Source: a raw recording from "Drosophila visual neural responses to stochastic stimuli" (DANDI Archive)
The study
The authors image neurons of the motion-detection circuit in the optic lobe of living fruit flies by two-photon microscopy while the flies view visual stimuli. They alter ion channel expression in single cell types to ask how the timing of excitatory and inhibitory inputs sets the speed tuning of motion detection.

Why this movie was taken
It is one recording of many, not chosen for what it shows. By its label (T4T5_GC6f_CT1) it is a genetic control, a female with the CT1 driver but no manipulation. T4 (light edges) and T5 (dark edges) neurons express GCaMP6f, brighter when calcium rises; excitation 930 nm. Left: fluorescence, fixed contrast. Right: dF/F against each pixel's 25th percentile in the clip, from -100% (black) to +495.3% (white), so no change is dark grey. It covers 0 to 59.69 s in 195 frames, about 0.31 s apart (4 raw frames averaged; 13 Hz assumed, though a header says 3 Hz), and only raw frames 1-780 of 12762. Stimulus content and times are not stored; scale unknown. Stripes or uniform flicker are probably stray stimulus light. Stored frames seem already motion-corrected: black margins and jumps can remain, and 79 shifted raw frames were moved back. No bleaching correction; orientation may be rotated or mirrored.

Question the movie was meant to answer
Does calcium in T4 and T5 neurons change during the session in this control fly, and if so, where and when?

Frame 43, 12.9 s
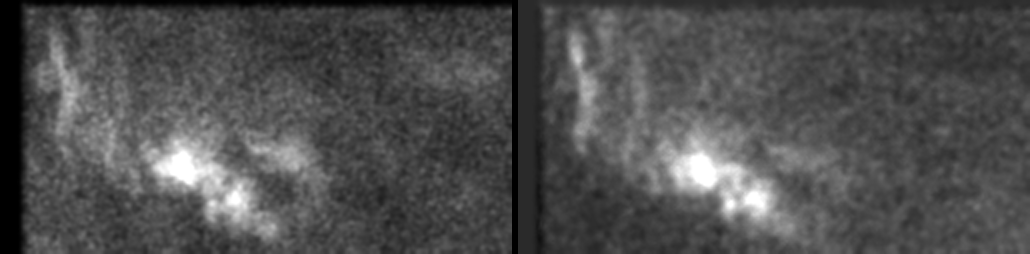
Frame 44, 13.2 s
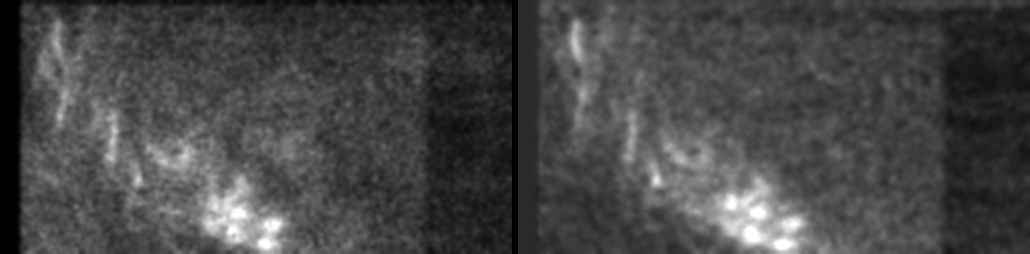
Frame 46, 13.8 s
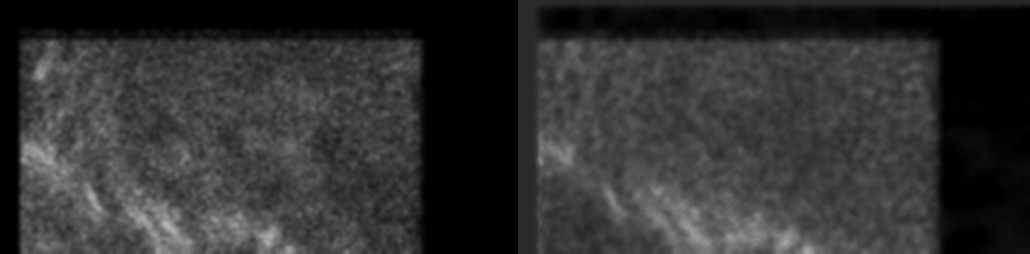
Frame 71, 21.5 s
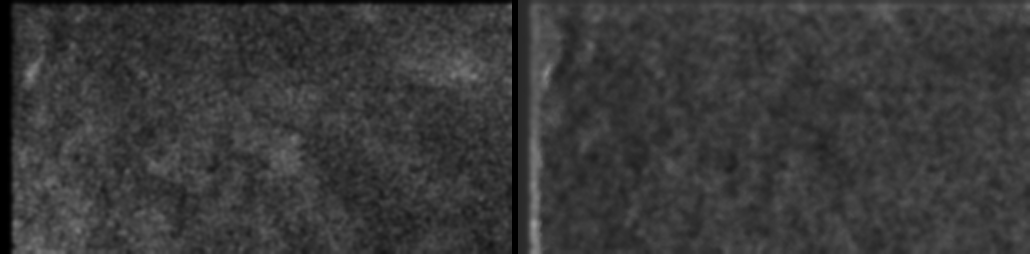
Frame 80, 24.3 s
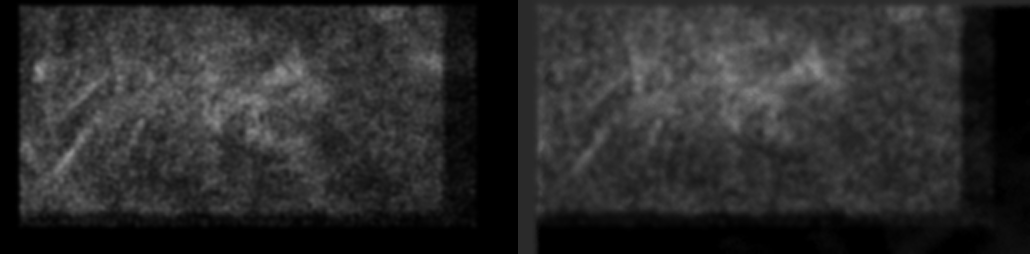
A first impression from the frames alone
Active track shifts sideways with sweep direction and not with light polarity. Seen: both downward bands meet the lower border nearer the edge strand (13.2 s, 25.5 s), while both upward bands enter it farther away (33.8 s, 45.8 s). The far-edge resting patch is in nearly the same place at 12.9, 34.2 and 45.8 s, so a whole-image shift does not explain the offset. Each pair contains one light rise and one fall. Known: T4/T5 terminals for opposite directions occupy different lobula plate layers. Inference: two adjacent layers may be seen side by side, each used by both ON and OFF pathways. With the polarity-dependent fibre tilt, this would sort direction and polarity along two separate anatomical features.

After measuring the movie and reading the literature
Opposite motion directions light up neighbouring bands
In this fly's motion-detecting cells, edges sweeping one way light up one band of tissue and edges sweeping the opposite way light up a parallel neighbouring band, whether the edge is light or dark, as the known layered wiring of the fly brain predicts.

The tests that would settle the mechanism cannot be run: there is no layer marker, no logged stimulus, and one sweep per direction and polarity. What follows is one movie of one fly.

T4 and T5 neurons report visual motion, T4 for light edges and T5 for dark edges, and their terminals lie in four layers of the lobula plate, one per cardinal direction (established; PMC5582866). The first reader saw that the moving band of calcium met the lower border nearer the edge strand when it travelled down and farther away when it travelled up, whatever the light polarity.

The observation holds in 4 of 4 sweeps. The order in which pixels peak is shared by the first two and by the last two, and reversed between the pairs. Background light rises at sweeps 1 and 3 and falls at 2 and 4, so direction and polarity are separable. Down bands cross the border near columns 117-128 and up bands near 161-172. Same-direction maps match best with a shift of 4-6 px, opposite-direction maps with 40-50 px. Of 102 blocks responding to both polarities, 88 prefer the same direction for both.

Could the processing have made this? Stored frames jump during responses, four raw frames are averaged, and some margins are lost. Landmarks mostly move less than 6 px, and the sorting survives without the two unregistered frames, with patch-registered frames only (58 of 68 blocks), and with no registration. Both down sweeps came before both up sweeps, but resting anatomy before and after matches nearly as well as split halves, so slow drift is unlikely; a brief focus change within sweeps is not excluded. The clip is only the first minute, so repeats are missing.

The best reading is two layers of oppositely tuned terminals, each shared by T4 and T5; the layers are inferred. Several measurements go against a clean split. Fourteen blocks disagree, one top region answers both ON directions equally, and the whole-frame index is weaker (0.52, p 0.016). In the left fibre zone maps are not clearly sorted by direction, but ON sweeps show fibres at about 93 degrees and OFF sweeps at about 70, which agrees with the reader's remark on tilt.

Two of five other movies, one marginally, also sort by direction; three sort by polarity despite opposite sweeps. Planes containing T4 and T5 dendrites could do this (inference), and it shows that the method does not force a direction result.

None of this is new. The nearest opened paper, PMC8769539, maps tuning by layer with the same sensor and moving edges. The source paper could not be opened. The finding is real, ordinary, and useful mainly for identifying the plane.

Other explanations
1. Image shift from motion correction following the bright band. Stored frames do jump, but the offset is 40-50 px against landmark scatter mostly under 6 px, and the sorting survives with patch-registered frames only. About 3%.
2. Slow focus drift. Direction order is confounded with time (down, down, up, up); resting anatomy is nearly unchanged (0.92-0.93 vs split-half 0.94). A brief focus change during sweeps is not excluded. About 5%.
3. Different screen position or extent for the two directions. It would move activity along the retinotopic axis; here bands in the same rows are displaced across it. Stimulus not logged, so not closed. About 5%.
4. Layers mixed with axon or dendrite neuropil in the same plane. Probably partly true (overlap ROI, left fibre zone); it adds to the main explanation. As a full replacement about 5%.
5. Noise: core index exceeds the 99% null and both polarities agree. About 2%.

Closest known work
Nearest: PMC8769539 (opened): GCaMP6f in T4/T5 terminals with ON and OFF edges, 1376 T4 and 2161 T5 units, tuning reported by layers A-D. Same sensor and stimulus class, eight directions, many planes, far more complete. Nothing about direction layers is left as new here.
PMC5582866 (opened): states that T4 and T5 project by preferred direction to one of four layers, citing Maisak et al. 2013 (not opened). Same principle.
PMC5047565 (opened): gratings in four directions activate separate sublayers; gratings do not separate ON from OFF.
PMC13211874 (opened): pixels grouped by ON/OFF preference, then by layer A-D; same sorting as an analysis step, different question.
Not found in the passages read: the ON/OFF difference in fibre tilt. No dedicated search was made for it.

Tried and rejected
Landmark shift: too small. Registration choice and the two unshifted frames: sorting survives all four versions. Slow focus drift: not seen. Registration jitter of +/-8 px: index stays at or above 0.34. Polarity as the sorter in this movie: whole-frame index 0.05, inside the null. Claim that all tissue is direction-sorted: rejected. Direction sorting as universal across recordings: rejected, 3 of 5 other movies are polarity-sorted. A first fibre-angle script failed on an indexing error and was rerun.

